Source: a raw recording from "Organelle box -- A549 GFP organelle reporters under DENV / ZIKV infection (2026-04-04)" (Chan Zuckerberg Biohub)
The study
Live A549 human lung adenocarcinoma cells, each well carrying one GFP-tagged organelle marker, were imaged in 3D every 6 h on a spinning-disk confocal under three conditions: uninfected, dengue-virus-infected and Zika-virus-infected. The collection lets organelles and cell appearance be compared across conditions; nobody chose this field for what it shows, and it may be uneventful.

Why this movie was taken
It is one of 8 dengue fields from well A2 with this marker; fields may overlap and are not independent replicates. Left: GFP-tagged LAMP1 (lysosome marker), maximum projection that may not span the whole cell depth, gamma 0.7, brightest parts may saturate. Right: label-free phase reconstructed from brightfield, one plane. 0.352 µm per pixel. Five frames, at 0, 6, 12, 18 and 24 h after the first; virus was added a few hours before filming, exact time and dose not given. No channel shows which cells are infected. Cells can move, divide or detach unseen between frames. Contrast is fixed across the related movies; bleaching, drift and focus were not corrected.

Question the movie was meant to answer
Do the LAMP1-GFP signal and the cells' number, shape and appearance in phase change over 24 h in the dengue condition, and if so, how do they compare with the uninfected and Zika wells?

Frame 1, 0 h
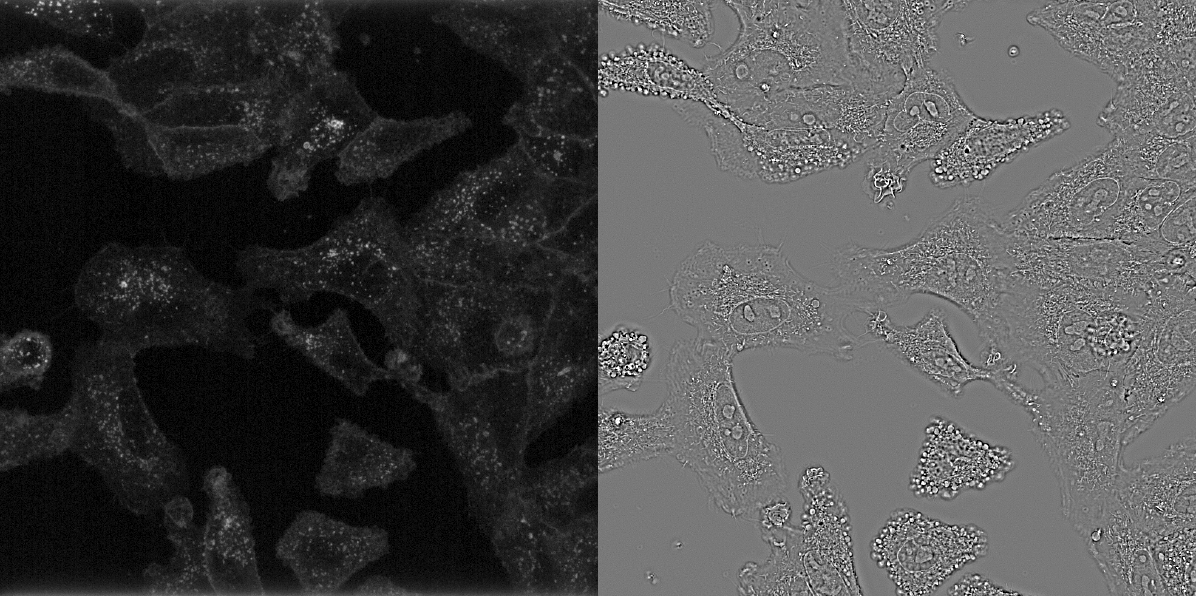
A549 cells, derived from alveolar epithelium, depend on lysosomes to degrade material delivered by endocytosis and autophagy. LAMP1, a heavily glycosylated protein of the lysosomal membrane, travels there from the Golgi, largely by way of the cell surface [PMC13193097], so LAMP1-GFP reports lysosomes and late endosomes but not their acidity or activity. From other work, dengue enters by endocytosis, fuses with acidified endosomes and replicates on remodelled ER; it also engages autophagy and lipid droplets. The experiment asks whether lysosome abundance or placement, and the cells themselves, change as infection proceeds.

At this first time point, most cells look adherent and intact: they are spread in sheets and loose groups over about 62% of the substrate, with clear nuclei and nucleoli in phase. Their lysosomes are discrete puncta, scattered in some cells and gathered beside the nucleus in others, probably by dynein-driven transport toward the microtubule-organizing centre. Fainter LAMP1 at cell margins and contacts probably reflects a surface pool.

The population is already mixed. Several compact or rounded cells are packed with refractile granules, often crowded at the cell margin, yet most granules lack a matching LAMP1 punctum, so they are probably not mainly lysosomes; lipid droplets, vacuoles or small surface blebs are possible. Uninfected wells hold similar cells at the same time, so infection is not needed to explain them. Stress or ordinary culture variation could, and no marker identifies which cells are infected.

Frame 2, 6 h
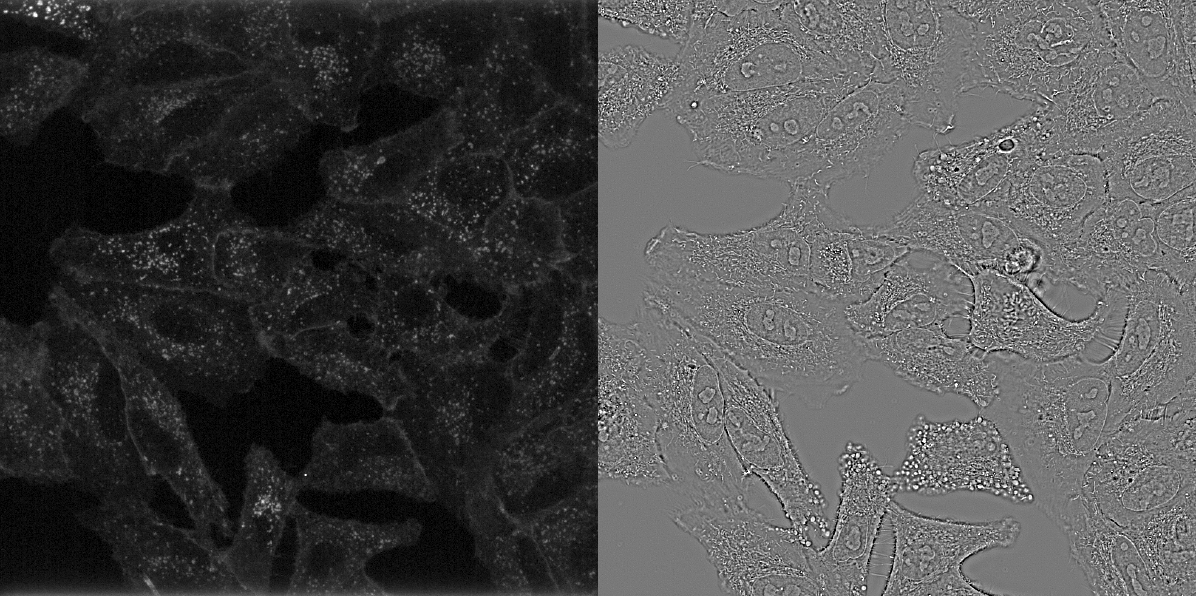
The A549 cells have spread and moved into open substrate, raising cover from about 62% to 82%. Visible nuclei rose only from about 31 to 35, so each cell now occupies more ground: spreading did most of this, with some cells added by migration or unseen division. Adhesion is also being lost locally. One cell has drawn in between its neighbours, with concave, raised edges and fine retraction fibres fanning across the gaps beside it, and similar fibres bridge another slit between cells.

Fewer compact, granule-packed cells remain. Where two of them stood at 0 h, spread cells with clear nuclei and few granules now lie, so the state is probably reversible, though six hours is too long to be sure they are the same cells and others may have detached. One angular cell is still full of refractile granules yet has only dim LAMP1 puncta, supporting the view that these are mostly not lysosomes.

Lysosomes remain small, discrete puncta, scattered or clustered near nuclei, at an unchanged density per cell area. A cell cut by the field's corner is much brighter in LAMP1 than the rest, probably because it expresses more of the fusion protein. Widespread cell damage is not evident, but that does not rule out infection: dengue replication could be under way without a visible effect.

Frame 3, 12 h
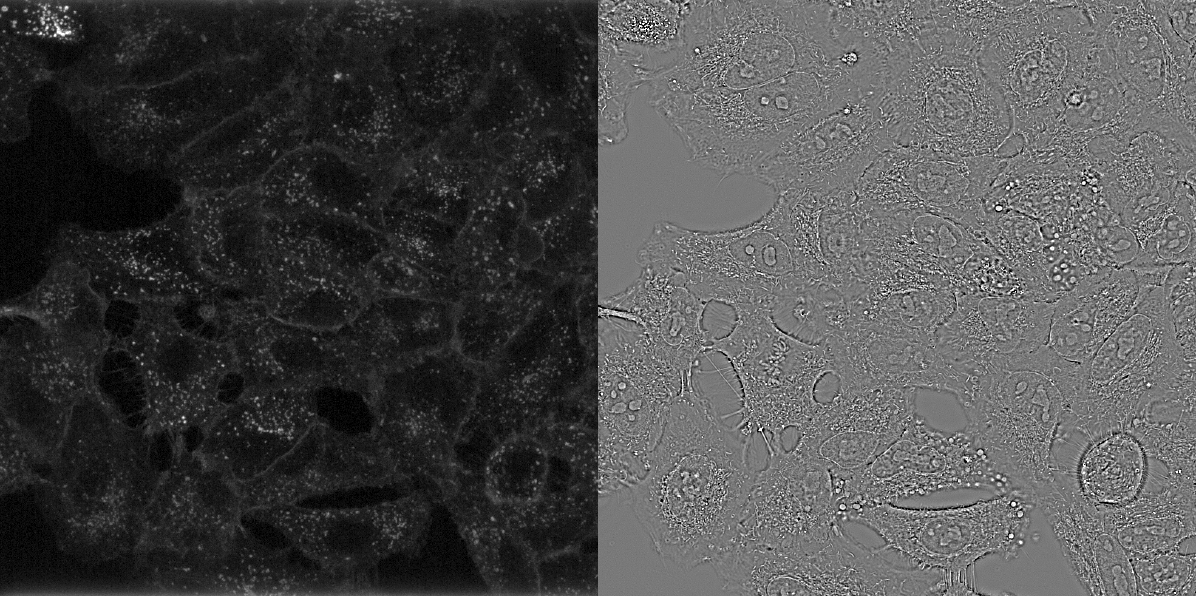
The A549 cells have closed much of the remaining space, with cover now about 92%. The broad gap in the lower part of the sheet is mostly covered, leaving small oval holes between neighbours. Visible nuclei rose by about as much as the cover, from roughly 35 to 40, so added cells account for the gain better than further spreading does; whether they divided or migrated in is not recorded. Thin strands cross several holes, probably retraction fibres left as cells pull back from one another. They carry faint LAMP1, which supports the idea of a surface pool because such fibres are largely plasma membrane.

One cell has rounded up within the sheet to about 25 µm, with LAMP1 puncta pushed to its rim, a darker centre and a halo of radial fibres still tying it to the substrate. Cells entering mitosis take down their focal adhesions and leave such fibres [PMC9106588], but cells rounding as they detach form them too [PMC10165398], and no chromosome plate is clear.

Granule-bearing cells persist. The one near the former angular cell looks flatter and less packed; if it is the same cell, the state partly reversed. Lysosomes remain small puncta, scattered or beside nuclei, without a population-wide shift. The brightest LAMP1 cell, at the field's corner, was already bright at 6 h, so it does not mark a new response.

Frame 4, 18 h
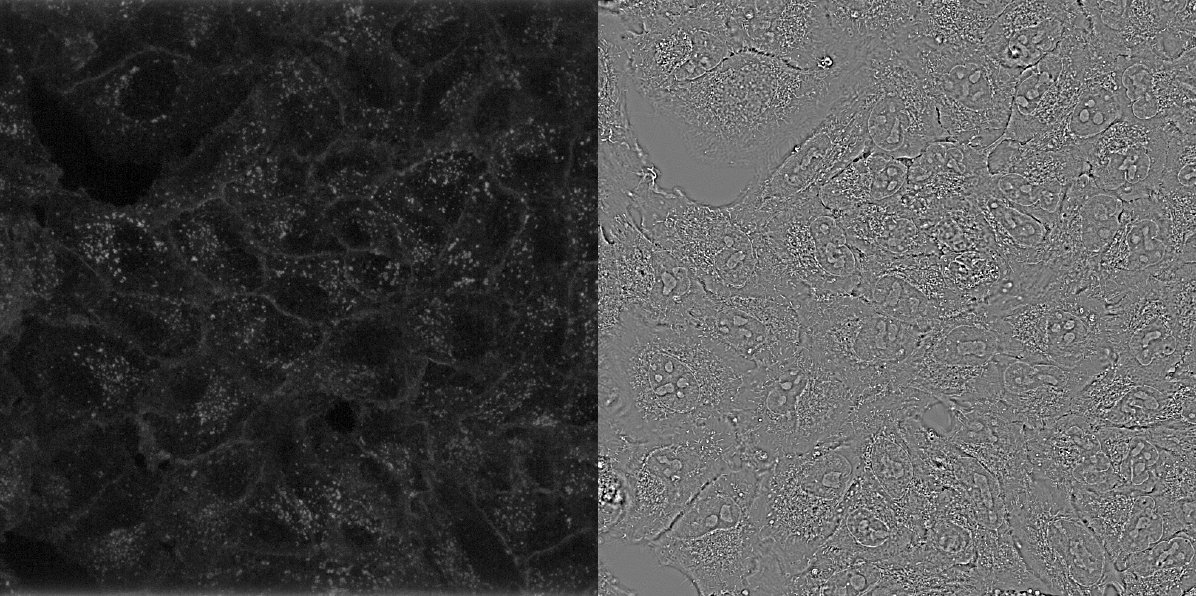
The A549 population has grown into a nearly confluent sheet. Visible nuclei rise from about 40 to just over 50 while cover gains only a few percent, so each cell now occupies less ground. Division probably contributes, since A549 cells divide about every 21 h [PMC4964947], though migration into the field could add cells too. The oval holes have mostly closed and their spanning fibres are gone, so neighbours have met along their edges rather than continuing to pull apart. LAMP1 still traces lines where cells meet, probably surface LAMP1 on two abutting or overlapping membranes, with no clear gain since 12 h. At the largest remaining gap, a cell extends a broad, thin lamella while its lysosomes stay around the nucleus.

The rounded cell is gone. Flat cells with nuclei facing each other across a LAMP1-marked border now lie about where it stood, which would fit daughters that have spread again; detachment and covering by neighbours remains possible. Conspicuous granule clusters are scarcer, although one packed cell lies at the field's edge, and the very bright LAMP1 cell is no longer seen in its corner.

Several cells have looser juxtanuclear lysosome clusters, but puncta are nearly as dense per cell area as before and only the brightest are slightly dimmer. Focus or bleaching could do that, so this is not lysosome loss. The sheet shows no widespread cytopathic damage.

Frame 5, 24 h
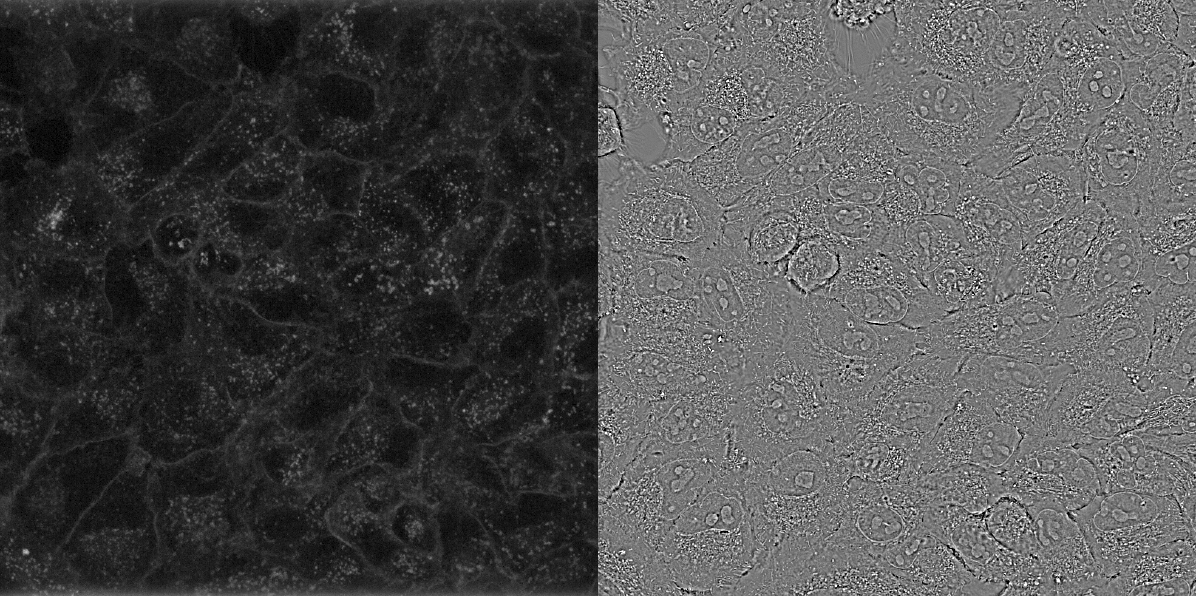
The A549 sheet is now almost complete, at about 99% cover, with nearly 60 visible nuclei, and it probably includes dividing cells. Two small rounded cells, 17 to 19 µm across, sit side by side where the sheet was flat at 18 h, each with a LAMP1 rim and a few coarse, clumped lysosomes. Sister cells just after cytokinesis would explain their pairing and size, close to the 20 µm expected for each half of a 25 µm mitotic sphere; two cells rounding from stress remains possible. Another rounded cell of similar size, with a central lysosome cluster, could be dividing or detaching; no chromosomes settle it.

Cells have covered most of the largest gap, but what remains is bordered by a contracted cell with fibres fanning from its edge. A second small opening has appeared at the upper edge, beside a rounded, granule-packed cell that trails similar fibres, probably left as it contracted. Adhesion is therefore still being lost locally.

One cell has a compact, bright juxtanuclear lysosome cluster and another holds coarse clumps, while most keep fine, scattered puncta. Puncta stay as dense per cell area as before; the brightest have dimmed a little further. Over 24 h, growing cover and cell number are clearer than any lysosome response. Uninfected fields fill in and lose brightness in their puncta too, so neither change can be attributed to dengue.

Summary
A549 cells use lysosomes to degrade endocytosed and autophagic cargo; LAMP1-GFP marks lysosomal and late-endosomal membranes, not their acidity or activity. At 0 h, flat cells in sheets and loose groups covered about 62% of the substrate, and several compact or rounded cells were packed with refractile granules. By 6 h, cells had spread to about 82% cover, fewer were granule-packed, and one was pulling in on retraction fibres. At 12 h, small holes crossed by LAMP1-bearing strands remained between neighbours, and one cell had rounded up within a halo of fibres. By 18 h, most holes had closed, nuclei were more numerous, and flat cells with facing nuclei lay where the rounded cell had been. At 24 h, the sheet was nearly complete, with a rounded pair that may be new sister cells and contracted cells at the last openings. Spreading did most of the early filling; later gains came with more cells, probably by division and migration. Visible nuclei roughly doubled, from about 30 to nearly 60. Lysosomes stayed mainly as small puncta at a steady density per cell area, with only the brightest dimming late. Widespread cytopathic damage never appeared.

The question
Within this field, cell number and cover clearly rise, cells become more tightly packed, and granule-filled cells become scarcer, though not absent. LAMP1 changes little: puncta stay near 50 to 54 per 1000 µm² of cell, and the contrast of the brightest falls by roughly a tenth, which bleaching, focus or crowding could explain. LAMP1-marked border lengthens about as much as the cell-covered area does. No consistent shift in lysosome position is evident by eye.

The comparison is limited to two uninfected fields, two Zika fields and one other dengue field. All fill in (uninfected to 93% and almost 100%, Zika to 94% and almost 100%), granule-packed cells occur in all three conditions, and the brightest puncta dim in every field. In one uninfected field, nuclei rose from about 29 to about 50. Very bright LAMP1 cells also occur in uninfected and Zika fields. Differences between fields of one condition are as large as those between conditions, so no dengue-specific change is seen. With one well per condition and no infection label, a small or delayed effect cannot be excluded.

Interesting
1. Granule-packed cells are common at 0 h and scarcer later, and most granules lack matching LAMP1 puncta. They could be lipid droplets, vacuoles or surface blebs in a stress state. Flat cells with few granules take the place of some by 6 h, so the state is probably reversible, and uninfected wells show it too. I am fairly confident that they are mostly not lysosomes. Lipid-droplet and membrane staining with imaging every 10 minutes would test this.

2. Visible nuclei roughly double in 24 h, close to what a 21 h division interval reported for A549 cells would give [PMC4964947]. Most cells in this field may therefore still be cycling, either uninfected or not yet arrested, although inward migration could inflate the count. Confidence is moderate. Tracking with a DNA marker plus dengue antigen staining would show which cells divide.

3. The small rounded pair at 24 h contains a few coarse LAMP1 clumps, unlike the fine puncta of flat neighbours. Lysosomes may cluster around division, or both cells may be stressed. Confidence is low from one frame. DNA and death markers with faster imaging would decide.

